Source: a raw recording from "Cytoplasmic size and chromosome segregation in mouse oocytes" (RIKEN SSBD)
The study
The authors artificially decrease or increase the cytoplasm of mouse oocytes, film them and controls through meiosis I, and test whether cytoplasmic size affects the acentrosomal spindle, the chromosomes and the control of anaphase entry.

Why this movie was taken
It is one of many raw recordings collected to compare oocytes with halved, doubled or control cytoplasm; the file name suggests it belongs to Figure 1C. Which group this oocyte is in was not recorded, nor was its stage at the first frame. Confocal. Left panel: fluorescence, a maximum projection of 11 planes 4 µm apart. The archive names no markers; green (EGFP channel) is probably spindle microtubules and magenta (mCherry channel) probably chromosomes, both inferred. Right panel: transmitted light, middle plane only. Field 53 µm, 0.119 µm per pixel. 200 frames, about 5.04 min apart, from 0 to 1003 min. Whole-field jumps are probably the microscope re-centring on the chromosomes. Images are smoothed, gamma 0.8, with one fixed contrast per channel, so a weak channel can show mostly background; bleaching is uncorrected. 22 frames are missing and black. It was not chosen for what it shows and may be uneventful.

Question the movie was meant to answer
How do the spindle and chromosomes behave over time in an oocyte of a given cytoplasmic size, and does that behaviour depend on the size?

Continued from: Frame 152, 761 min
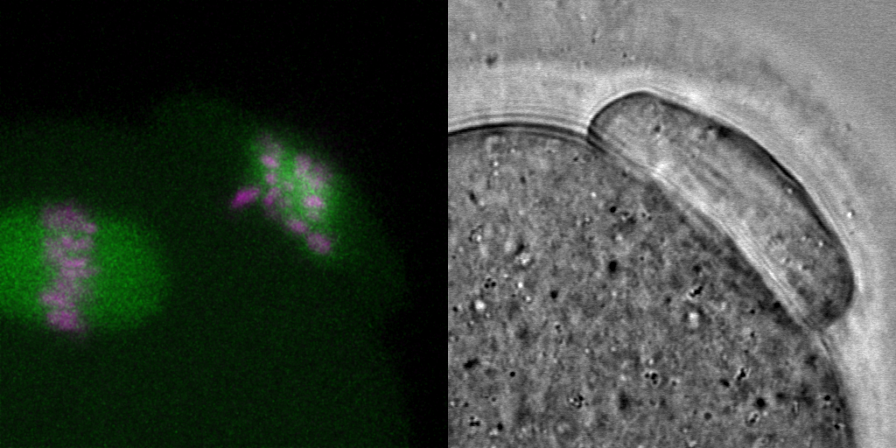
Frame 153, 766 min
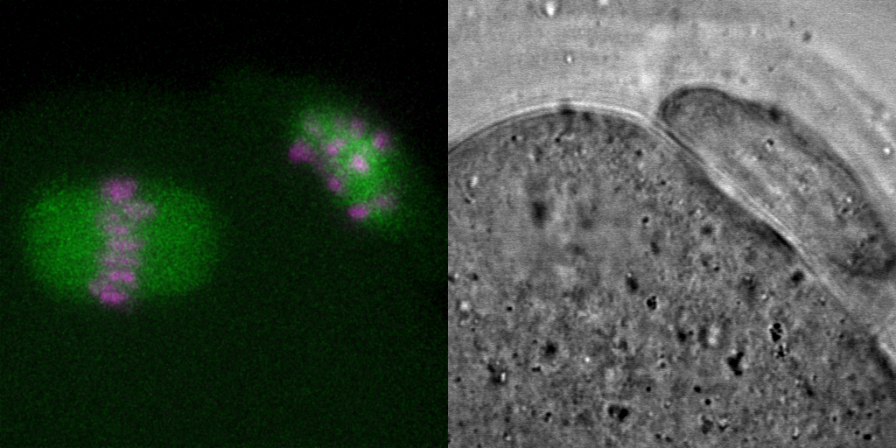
The oocyte is holding its meiosis II chromosomes at the spindle equator, with no sign of anaphase. Both poles are back in view, so the length I could not read at 761 min is now clear: the probable microtubule array is about 23 by 14–15 µm, close to its size at 696 min. The plate sits midway between the poles, as expected if sister kinetochores are under balanced pull while cohesin holds the chromatids together. Its slight unevenness is within the earlier rocking, and the spindle axis remains roughly parallel to the nearby cortex.

In the polar body, the projecting chromosome now looks rounder and sits at the edge of the probable microtubule mass, having shifted only 2–3 µm relative to its neighbours. Capture by microtubules is possible, but rotation of a rod toward the viewer would look the same. The other chromosomes remain mostly around the mass's margin, without a plate, so gathering has still not become biorientation.

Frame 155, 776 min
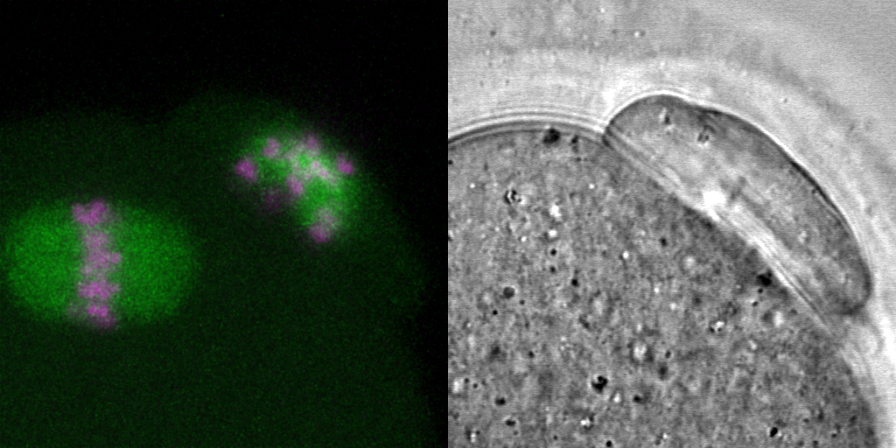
The oocyte is maintaining its metaphase II arrangement. The chromosomes form a slightly more even band across a probable microtubule array still about 22 by 15 µm, with no second set moving away. Balanced pulling on cohesin-linked sisters probably continues, and ten more minutes only modestly strengthens the case for arrest.

The polar body keeps rearranging its chromosomes without aligning them. Its group changed from a compact oval to a more open, bent cluster, and the chromosome at one end again stands clear of its neighbours. This weakens the idea that it had been stably captured by 766 min. Weak or unbalanced attachments could allow such shuffling, but rotation of the cluster in depth would also alter the projection.

The polar body remains about 37 µm long, so this is not a further contraction. Its flank is now separated from the oocyte by a bright cleft, which fits two apposed membranes; the altered focus makes the cleft clearer, so it does not show new detachment.

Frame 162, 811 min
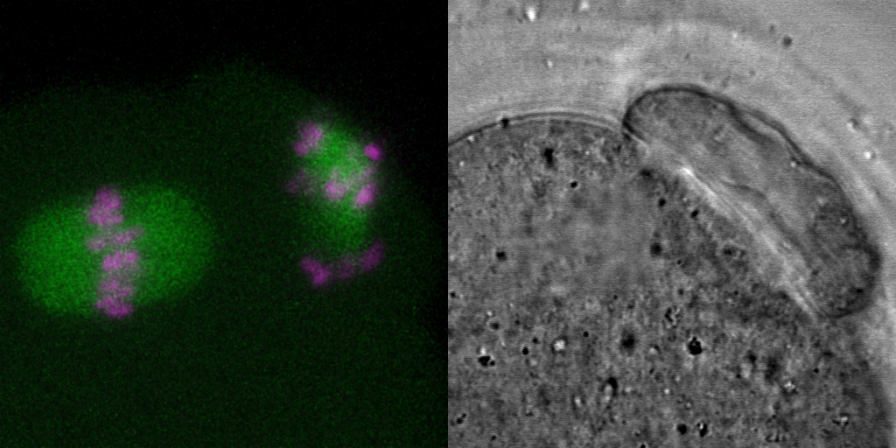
The polar body has split its chromosomes into two unequal groups, while the oocyte keeps its sisters on the metaphase II plate. The polar body's cluster was still loose and irregular at 786 min. By 801 min several chromosomes lay at its side toward the oocyte, and by 811 min they formed a short row roughly 12 µm from the main group, up from about 8–9 µm. Probable microtubules span the gap but stay brightest in the main group. Pushing or pulling within this array probably contributes, reversing the earlier gathering. Anaphase-like separation is possible, but no plate preceded it, the groups are unequal and sister splitting is unresolved; rotation in depth could exaggerate the spacing.

The polar body's smooth outer edge became folded by 811 min, perhaps through renewed cortical contraction, although focus also shifted toward the oocyte spindle.

In the oocyte, a chromosome projecting toward one pole at 806 min had largely returned by 811. The spindle remains about 23 by 15 µm, consistent with continuing arrest.

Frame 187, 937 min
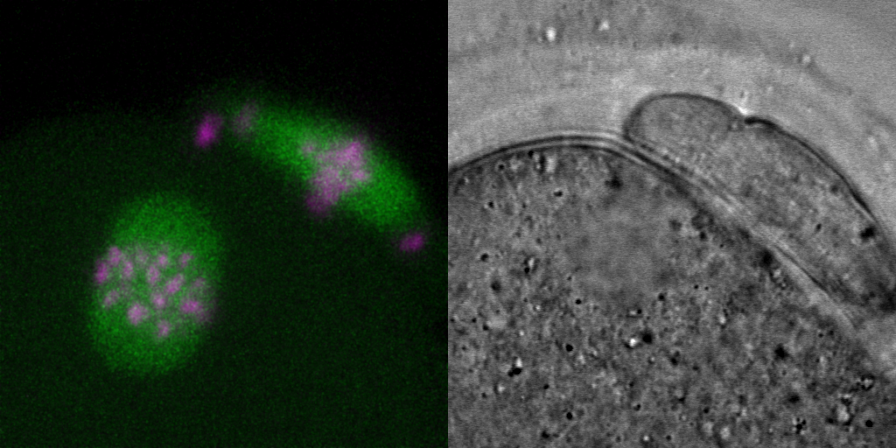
The oocyte's meiosis II spindle has turned while holding its sister chromatids together, almost five hours after alignment, further supporting arrest. Its axis rotated steadily, by about 30° between 832 and 877 min and about as much again by 937 min, some 65° in all since 811 min. The array is still about 22 by 15 µm, so it rotated intact, probably under actin-driven cytoplasmic or cortical forces. The plate opened to about 11 µm along the axis, as fewer than about 20 separate bodies across the middle, with both poles clear; this fits a plate seen obliquely better than anaphase, though some loosening is possible.

The polar body first spread its chromosomes much further. By 842–847 min they were strung over about 33 µm along a thin, stretched microtubule signal, with clusters at the middle and toward both ends. By 862–877 min nearly all had regathered into one group about 15 µm long, so the split at 811 min was not a committed anaphase. Its probable microtubules then formed a spindle-like array about 25 µm long, with a central cluster about 9 µm across. From 912 min, three chromosomes have sat at its two ends, so congression is partial, probably because some attachments are faulty. The outer edge had smoothed by 877 min, perhaps as cortical tension eased, but a new notch appeared by 932–937 min.

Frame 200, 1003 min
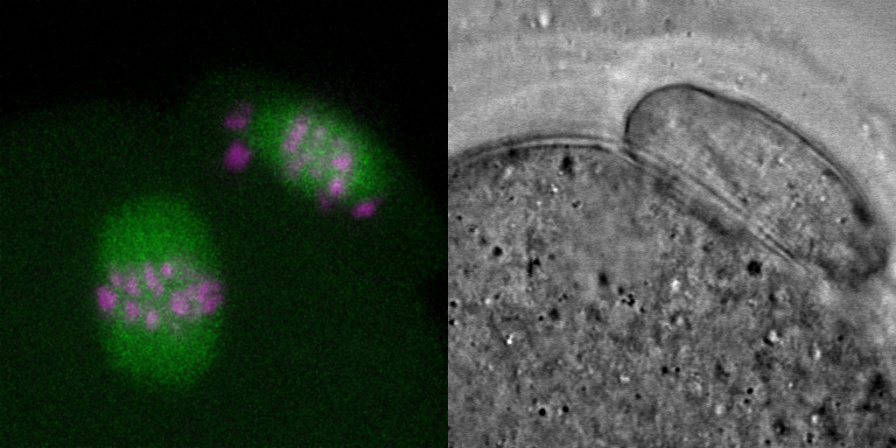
The oocyte keeps its sister chromatids together at the metaphase II equator to the end of the recording, six hours after alignment. Its opened plate had narrowed from about 11 to 9 µm along the spindle axis by 958 min, between two clear poles, and has stayed a band. The reclosing supports an oblique view or modest loosening at 937 min rather than anaphase. The spindle turned a further 20° or so, mostly by 973 min, then held its direction. It remains about 23 by 15 µm, consistent with sustained Emi2-dependent arrest.

The polar body's spindle-like array has not been stable. It shortened from about 25 to 18 µm while the outlying chromosomes at its ends drew from about 28 to 17–18 µm apart, mostly by 983 min. The cell stayed near 38 µm long, so its cortex did not simply compress the array; microtubule loss, weak pole-separating forces or tilt could explain this. Its central cluster loosened into two irregular groups about 7 µm apart, but the persistent outliers and earlier reversals argue against calling this anaphase.

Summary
A mouse oocyte halves its chromosome number without centrioles: microtubules assemble around chromatin, align bivalents, then separate homologues very asymmetrically. With markers inferred, this oocyte broke down its nucleus between 30 and 40 min. By 96 min it had a microtubule mass with bivalents mostly at its surface; by 277 min these formed a belt across a bipolar spindle about 28 µm long. Alignment was nearly complete by 297–363 min, while the spindle crept toward the cortex. Later scattering of the belt was probably largely tilt.

Homologues began to part between 489 and 499 min, and the sets reached 32 µm apart by 549 min with no obvious laggard. A furrow squeezed the midzone, which gained a dark central line (559–565 min) and then a gap (590 min). The set that first led into a cortical protrusion ended up in the oocyte, and the set left behind went into a second, smoother lobe that became the flattened polar body. The oocyte entered meiosis II without a visible nucleus, aligned its chromosomes by 640 min and showed no sister separation through 1003 min, consistent with metaphase II arrest. The polar body repeatedly rearranged its chromosomes without stable alignment.

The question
The movie answers partly. It shows the behaviour over time well: microtubule assembly and outward bivalent transport (66–151 min), congression (171–297 min), long metaphase with ambiguous loosening (398–489 min), anaphase about 7.7 hours after nuclear breakdown (489–504 min), and a stable second plate (640–1003 min). No gross missegregation was visible, and the two anaphase sets carried roughly equal chromosome signal, but exact counts and kinetochore attachments were not resolved.

It does not answer whether size matters. There is one cell, its group is unknown, and it is never wholly in view. Circles through the visible cell edge give a diameter near 73 µm from 0 to 277 min; the curve then tightens beside the spindle, so later fits are unreliable. Three companion oocytes, also of unrecorded group, give early diameters of roughly 56–72 µm, with this cell near the upper end. That makes a halved cell less likely but does not assign a group. Comparison with measured control, halved and doubled oocytes is needed.

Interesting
The first protrusion did not become the polar body. The set that entered it at 504 min moved from about 5 to more than 24 µm from the cell edge by 549 min, as the protrusion filled with cytoplasm and its cleft disappeared; the opposite set was extruded. In other mouse oocytes, spindles lying flat near the cortex divide nearly equally unless one pole migrates and protrudes (PMC6168559). Perhaps both sets can claim the cortex and the oocyte can reverse its choice. I am confident of the exchange, less of the cause. Whole-cell volume imaging with actin and myosin labels, or ablation of one protrusion, would test it.

The polar body kept a dynamic microtubule signal for about six hours. It gathered, split, stretched its chromosomes over 33 µm at 842 min and regrouped them within 20 min, yet left outliers at 1003 min. Confined cytoplasm may lack enough spindle or attachment factors. I am confident of the rearrangements, less of the cause. Kinetochore labelling, cold-stable microtubule assays and measured polar body volumes would test it.

The metaphase II spindle turned about 85° between 811 and 1003 min without changing size. Weakened cortical anchoring or cytoplasmic streaming could explain this. The turn is clear, its cause speculative. Tracking actin and flow, with Arp2/3 inhibition, would help, as would checking whether manipulation or imaging stress contributes.

